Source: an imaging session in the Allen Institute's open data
# A few deep VIP cells outlast a walk, and strong gratings interrupt them

The mouse in this session hardly ran. It sat for minutes at a time, took a few slow steps and sat again. Those isolated walks exposed something that steady running would hide. Most VIP interneurons in its primary visual cortex lit up with the steps and subsided within a few seconds. Six cells, all more than 200 µm deep, often stayed active for tens of seconds. High-contrast gratings repeatedly cut this activity off, and it came back in the grey gaps between them.

The simplest picture is of two influences on different clocks. A slow drive, tied to the animal's state, sets how active a VIP cell can be. A fast visual suppression decides, moment by moment, how much of that drive gets out.

## The circuit and the experiment

VIP cells are inhibitory neurons named for a peptide they make, vasoactive intestinal peptide. Other work has established that they inhibit somatostatin interneurons, which inhibit both pyramidal cells and the VIP cells themselves. An active VIP population can therefore lift inhibition from the cortex. Locomotion recruits VIP cells, whereas large, high-contrast gratings recruit somatostatin cells and suppress VIP cells (Millman and colleagues, eLife, 2020).

Here the VIP cells of one five-month-old male mouse carried the calcium indicator GCaMP6f. They were imaged for 63 minutes, about 11 times a second, in eight planes from 58 to 286 µm below the surface. This account concerns 76 clear, active cell bodies, with those evidently seen in two planes counted once. Activity is given as ΔF/F, the fractional rise in fluorescence above baseline. It is an indirect measure of firing.

The mouse watched passively, with no task. Gratings drifted in one of eight directions for two seconds, separated by one second of grey. Two contrast blocks varied contrast from 5% to 80% at a drift rate of 1 Hz. They alternated with two speed blocks, which varied drift rate from 1 to 15 Hz at 80% contrast. Of 1,120 trials, 31 left the screen grey, and six minutes of grey divided the session in half. Below, "faint" means 5–10% contrast, "slow" means 1 Hz and "fast" means 4–15 Hz.

The wheel moved for only 8% of the session. A typical bout lasted 7 seconds and peaked at 6 cm/s.

## Six deep cells keep going after the mouse stops

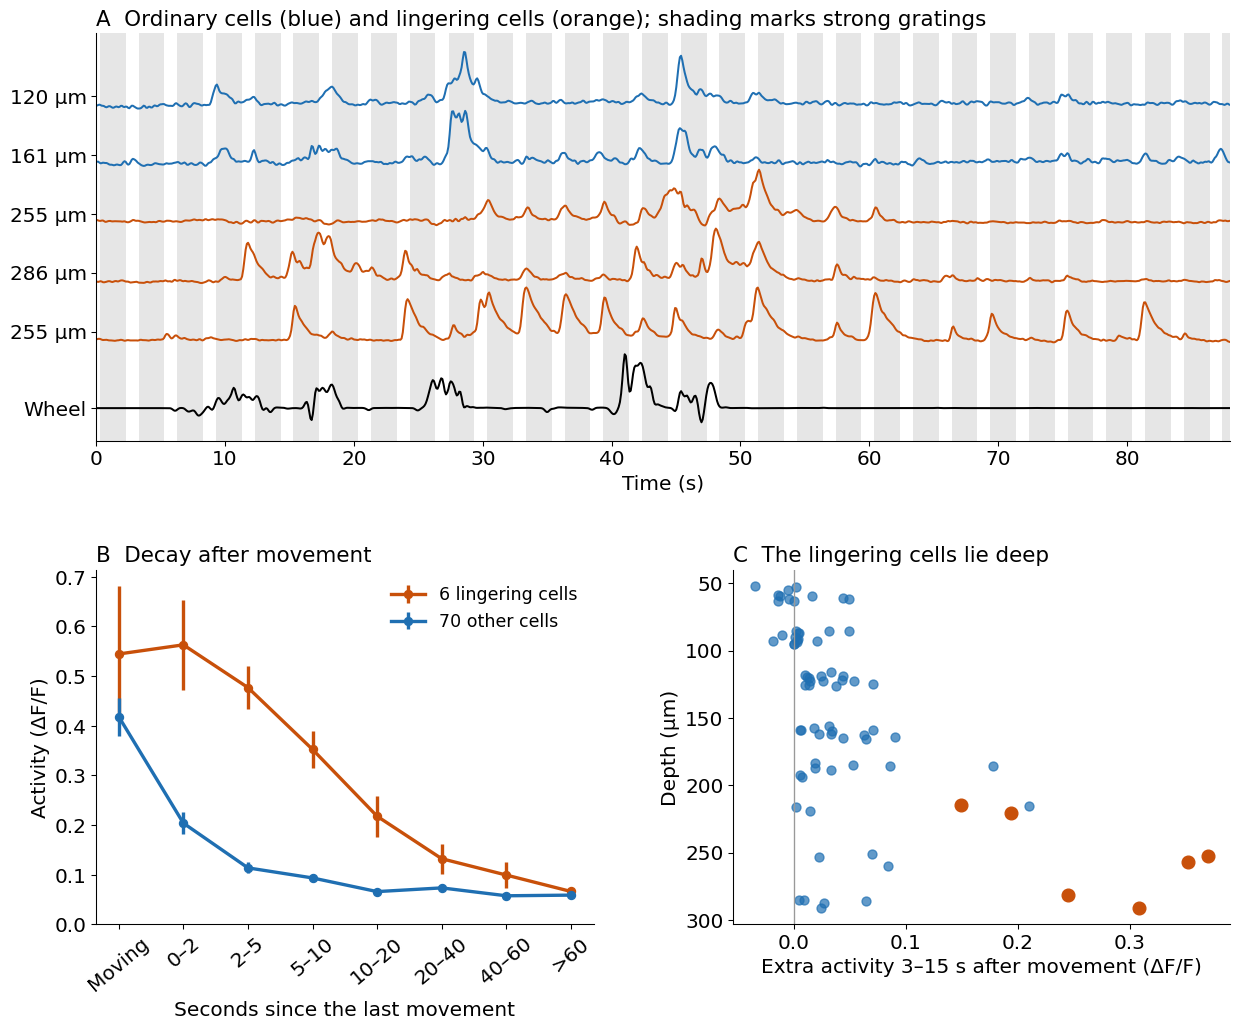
*A: five cells, each scaled to its own peak, around a cluster of short walks. B: activity against time since the last movement. C: each cell's after-movement activity against its depth, with points spread slightly for visibility. Error bars and bands in all figures are standard errors.*

Even these modest movements were a powerful drive. They raised activity in 66 of the 76 cells and lowered it in one. Eight of the ten cells that were not recruited lay in the top two planes, within about 90 µm of the surface.

Seventy cells, taken together, followed movement closely. They averaged 0.06 at rest and 0.42 during movement, and reached half their peak 0.9 seconds after the wheel began to turn. Afterwards they decayed with a time constant of 2.3 seconds (95% interval 1.2–4.5).

The other six started later and ended much later. As a group they took 3.1 seconds to reach half their peak, and their time constant of decay was 12 seconds (8–17). Between 3 and 15 seconds after the last step they averaged 0.34, nearly five times their resting level of 0.07. The other cells had by then fallen to 0.09. The effect varied from walk to walk, exceeding 0.2 after 10 of the 15 walks that were followed by a long pause. The most extreme lingering cell was actually suppressed as a walk began, from 0.40 to 0.15, and was more active after movement than during it.

All six lay at 220–286 µm. They made up 6 of the 17 cells at those depths, against none of the 59 above. Four of them were the top four lingerers in each of two separate halves of the bouts. The remaining two were matched in size of effect by two less reliable cells, at 189 and 220 µm, so the group may be the end of a continuum.

Slow clearance of calcium cannot explain the lingering, because it consisted of fresh transients with sharp rises. It appeared both early and late in the session, and it remained when even tiny twitches of the wheel were excluded. It was also about 15 or more times larger in the cell bodies than in the surrounding tissue. Nor did it simply mark a restless period: in the seconds before a walk from rest, the six cells averaged only 0.12.

A plausible source is acetylcholine. In other mice, cholinergic axons in cortex quieten slowly after walking, in step with the pupil, while noradrenergic axons quieten quickly (Reimer and colleagues, Nature Communications, 2016). In slices, a cholinergic agonist switches one class of VIP cells from irregular to sustained firing (Goff and Goldberg, eLife, 2019). My guess is that the lingering cells are a deeper subtype that is especially sensitive to such a slow signal. This session measured neither acetylcholine nor molecular identity. The cells could be following arousal, or body movements that the wheel does not register.

## Strong, fast gratings veto most of the movement signal

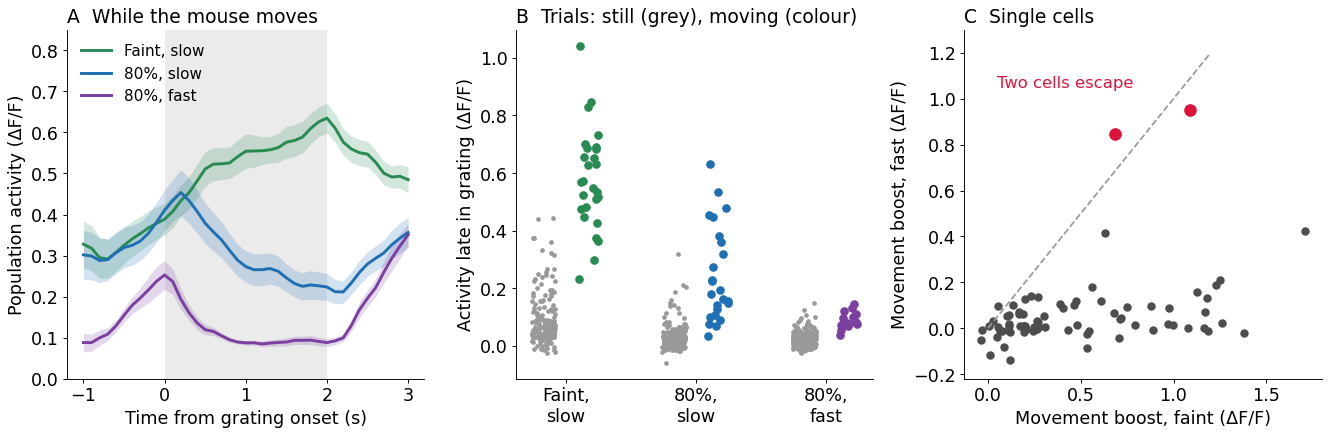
*A: population activity during movement, with the grating shaded. B: single trials. C: how much movement added to each cell's activity under faint and under fast gratings. The dashed line marks equal effects.*

What a walk did to the VIP population depended on the screen. In the second half of a faint grating, movement raised activity from 0.09 to 0.58 (27 moving trials). Under a slow grating of 80% contrast, it raised activity from 0.03 to 0.25 (24 trials). Under a fast grating, it raised activity only from 0.02 to 0.09 (14 trials from nine bouts). High contrast alone thus removed about 55% of the absolute boost, and high contrast with fast drift about 85%, although the mouse moved at 2–3 cm/s in all three cases.

The gratings scaled down resting activity too, so movement still multiplied activity about fourfold under fast gratings, against sixfold under faint ones. Even so, VIP cells in a walking mouse watching a fast grating were only about as active as in a resting mouse after minutes of grey screen (0.08).

Moving trials were few, and most of the faint ones came early in the session. But drift rate also mattered among trials interleaved in the same blocks. The eight moving trials with slow gratings there averaged 0.31, and seven gave more activity than any of the 14 with fast ones.

The drive survived the veto. Within a second of a fast grating ending, the population in these moving trials had climbed back to 0.33. The lingering cells showed the same thing with the mouse at rest. In the period 3–20 seconds after a walk, they swung from 0.16 at the end of a fast grating to 0.50 at the end of the gap. More than a minute after a walk, the same swing ran only from about 0.06 to 0.10. Their interruption needed contrast more than speed: soon after a walk, slow gratings of 80% contrast pushed them just as low (0.15), whereas faint ones left them at 0.48. Since the lingering outlasts these interruptions, it probably rests on a slow input or a slow change in excitability, and not on continuous firing.

Two cells escaped the veto in both speed blocks. They lay at 255 and 286 µm, and the deeper was also a lingering cell. Movement added about 0.9 to their activity under fast gratings, much as it did under faint ones, compared with 0.015 in the median cell. Two others, at 120 and 161 µm, kept a boost of about 0.4, which for the first was only a quarter of its boost under faint gratings. A few VIP cells therefore go on reporting movement when the rest have been largely shut down.

Other work found that locomotion boosts VIP responses to small gratings but not to large ones, which favour somatostatin cells (Dipoppa and colleagues, Neuron, 2018). Drift rate may shift that balance too. My guess is that somatostatin cells impose the veto, and that the escaping cells receive less of their inhibition. A withdrawal of excitation would look much the same in calcium.

## Suppression arrives quickly and lifts slowly

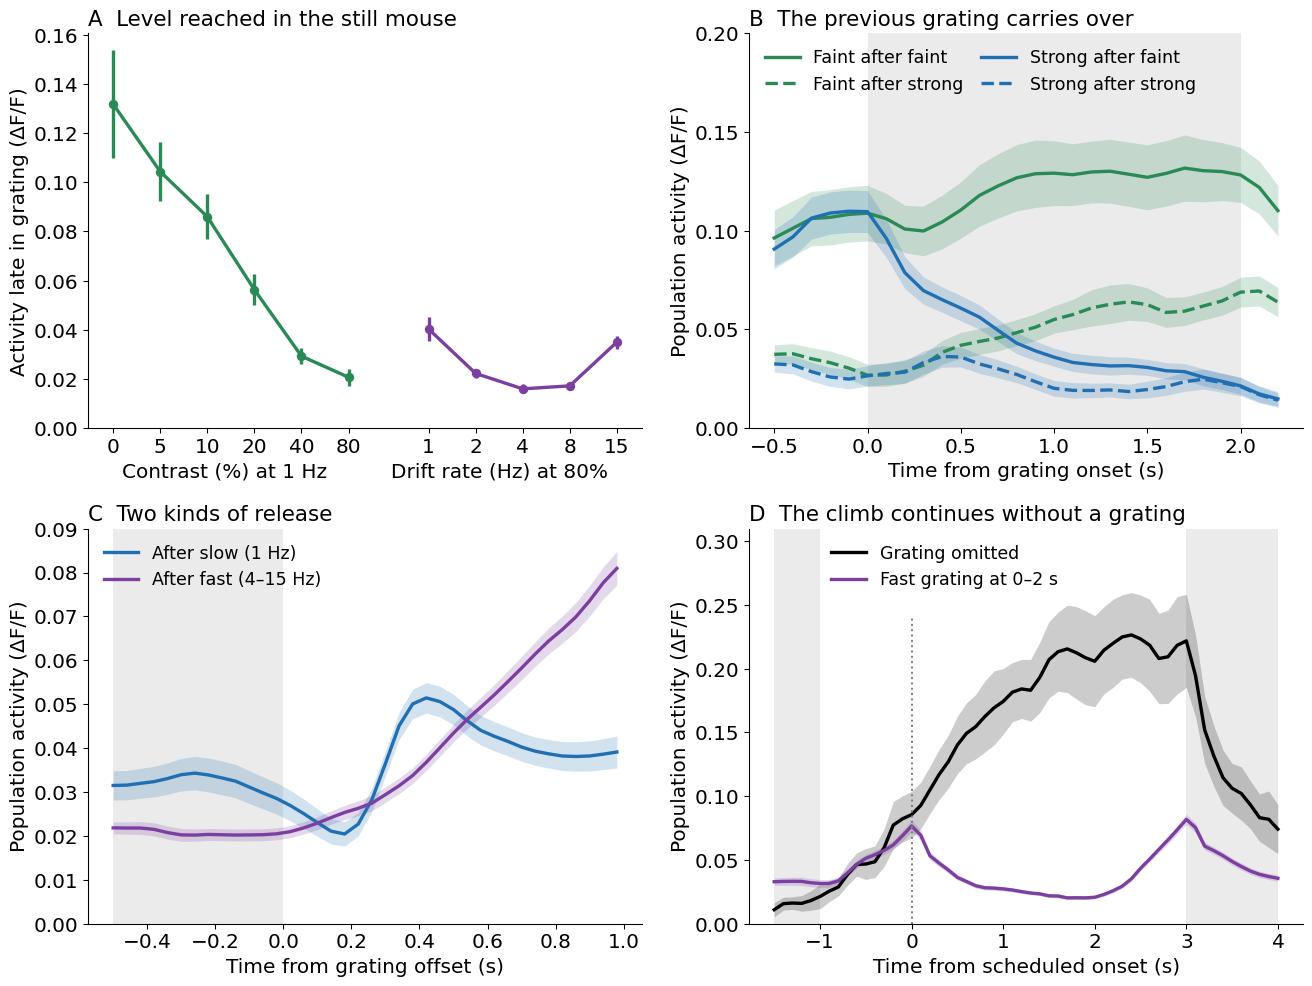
*All panels show the still mouse, and shading marks gratings. A: activity late in the grating. B: the effect of the preceding grating, where "strong" means 40–80% contrast. C: the second after an 80% grating ends. D: trials in the speed blocks with the grating omitted.*

In the still mouse, activity fell steadily as contrast rose. It was 0.13 on grey trials, 0.10 at 5% contrast, 0.06 at 20% and 0.02 at 80%. Among drift rates, 4 and 8 Hz suppressed most. Relative to the preceding gap, fast gratings suppressed 71 of the 76 cells and excited none, and the fall was half complete in about a quarter of a second. The decay of the indicator makes that an upper limit. The dimming was about seven times larger in cell bodies than in the tissue around them.

Recovery took longer than the one-second gap, so each grating inherited something from the one before. During a faint grating the population reached 0.13 if the previous grating had also been faint, but only 0.06 if it had been of 40–80% contrast. The difference had the same sign in 70 cells, and it was present two to three seconds after the earlier grating had gone. Firing estimated from the calcium signal was at most about 30% lower by then, where fluorescence was halved, so the indicator probably exaggerates the effect.

This memory was short and simple. The grating two trials back had no detectable effect. The earlier grating shifted the starting level while leaving the size of the subsequent rise about the same. A new high-contrast grating all but erased the difference, bringing activity to 0.02–0.03 whatever had come before. Mutual inhibition between VIP and somatostatin cells could produce this quick fall and slow return, if the side that has just won gives way only gradually.

Slow recovery also changes what a "response" means. Forty-five cells rose significantly during 5% gratings compared with the preceding gap, which looks like a preference for faint stimuli. Yet the population rose no higher than it did on the eight still grey trials in the same blocks, so some of the apparent excitation may be release from earlier suppression. Those grey trials cannot settle how much, because most happened to follow faint gratings and started higher (0.11 against 0.07).

## The same cells have two ways of coming back

After a slow grating of 80% contrast, the population dipped briefly and then gave a short burst. The burst was half grown at 0.32 seconds, peaked at 0.42 seconds and then sagged. The rise from the dip was significant in 46 cells, and about 32 cells clearly exceeded their level late in the grating. The rise was commoner near the surface, occurring in 41 of the 59 cells above 200 µm and 5 of the 17 below.

After a fast grating, the population instead rose in a steady ramp, and 68 cells were still climbing in the second half of the gap. By the end of the gap, activity stood at 0.074, compared with 0.046 after slow gratings in the same blocks. The stimulus chose the pattern, since 43 of the 46 bursting cells also ramped. Both patterns remained on trials with virtually no wheel motion.

Cells joined the ramp in a repeatable order. Early ones were halfway up at 0.44 seconds and late ones at 0.80 seconds (10th and 90th percentiles), and the order agreed between alternate trials with a correlation of 0.53. Cells with large bursts after slow gratings tended to lead. Depth did not clearly predict the order.

One guess is that the burst is a true visual response to the pattern vanishing. Slow stripes dwell long enough to adapt the cells beneath them, so their removal is a sharp local change, whereas fast stripes average towards grey. The ramp looks more like a slow release from inhibition. It is not simply proportional to the preceding suppression, however. Gratings at 15 Hz suppressed less than those at 4 Hz, yet were followed by the highest activity.

## An omitted grating lets the ramp run on

Because the ramp peaks just as the next grating arrives, it could be read as anticipation. VIP cells in trained mice do ramp between familiar images, and ramp further when an image is omitted (Garrett and colleagues, eLife, 2020).

The cells here did something similar with no task or reward. On the 12 still trials in the speed blocks when the grating was omitted, activity climbed straight through the scheduled onset with no evident step. It levelled off near 0.2 about two and a half seconds after the last grating, and stayed there until the next one knocked it down. That plateau was more than twice the 0.08 seen in the last four minutes of the long grey period, although arousal may have differed between the two.

The cells therefore appear to overshoot after sustained stimulation. Nothing in this time course requires them to know when the next grating is due, and a rebound that each grating cuts short would be enough. With only one gap length in the experiment, prediction cannot be excluded.

## Direction matters when gratings are strong and slow

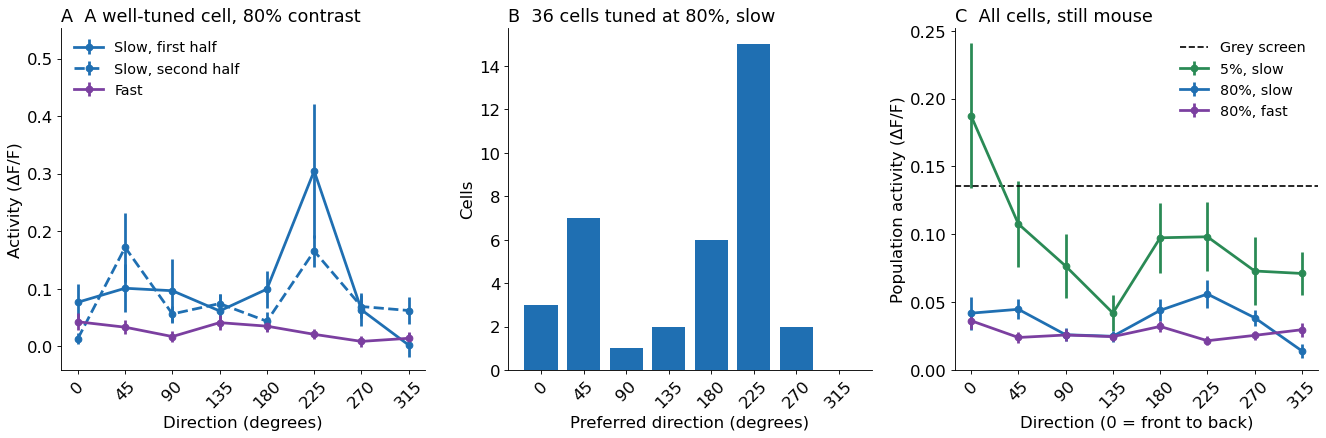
*A: one cell's tuning in the two halves of the session. B: preferred directions of the tuned cells. C: population activity by direction, with grey trials from the contrast blocks as the dashed line.*

Fast gratings suppressed almost indiscriminately. Only four cells distinguished their directions, despite 293 still trials. With slow gratings of the same contrast, 36 cells did so from just 170 trials. Tuning for slow gratings repeated between the two halves of the session, with a median correlation of 0.52, whereas shuffled trials rarely reached 0.30. Twenty-seven cells were still tuned after allowing for the surrounding tissue and for fluctuations shared by the population.

Preferences were lopsided. Twenty-two of the 36 cells favoured one oblique axis, 45° or 225°, and only two favoured the axis at right angles to it. This bias belonged to the population as a whole. The surrounding mesh of VIP processes showed it too, and once the shared signal was set aside the cells' own preferences were spread around the compass. VIP cells may inherit such a common bias from nearby pyramidal cells, but it was not evident at 40% contrast, and one 400 µm patch of cortex cannot show that it is general.

Context mattered too. The identical slow grating left twice as much activity in the speed blocks as in the contrast blocks (0.04 against 0.02). Its tuning was also clearer there, with at least 16 tuned cells against two when the block types were taken separately. Perhaps a run of high-contrast gratings tires the suppressive pathway and uncovers tuned excitation.

The best-known VIP preference, for faint front-to-back motion, was only weakly present. At 5% contrast that direction gave 0.19, against 0.08 for the others. The effect rested on ten trials, was statistically marginal, did not clearly exceed the grey-screen level and was absent at 10%. This fits the report by Millman and colleagues that the preference is weak in stationary mice.

## What this adds up to

None of the 76 cells ignored the screen. Every one changed its activity during or just after some kind of grating, including the five that fast gratings did not significantly suppress. A search for excitation alone would have missed much of this. Cells that stayed dim and silent for the whole hour could not be included, so the true share of unresponsive VIP cells is unknown.

In this one mouse, VIP cells were most active when the animal moved and the screen showed little. If they disinhibit pyramidal cells as they do in other experiments, a short walk should open a window of increased sensitivity. That window would last a few seconds through most VIP cells, and tens of seconds through a few deep ones. Strong visual motion, especially when fast, would largely close it within a second, and it would reopen when the motion stopped. Pyramidal and somatostatin cells were not recorded, so this consequence remains a prediction.

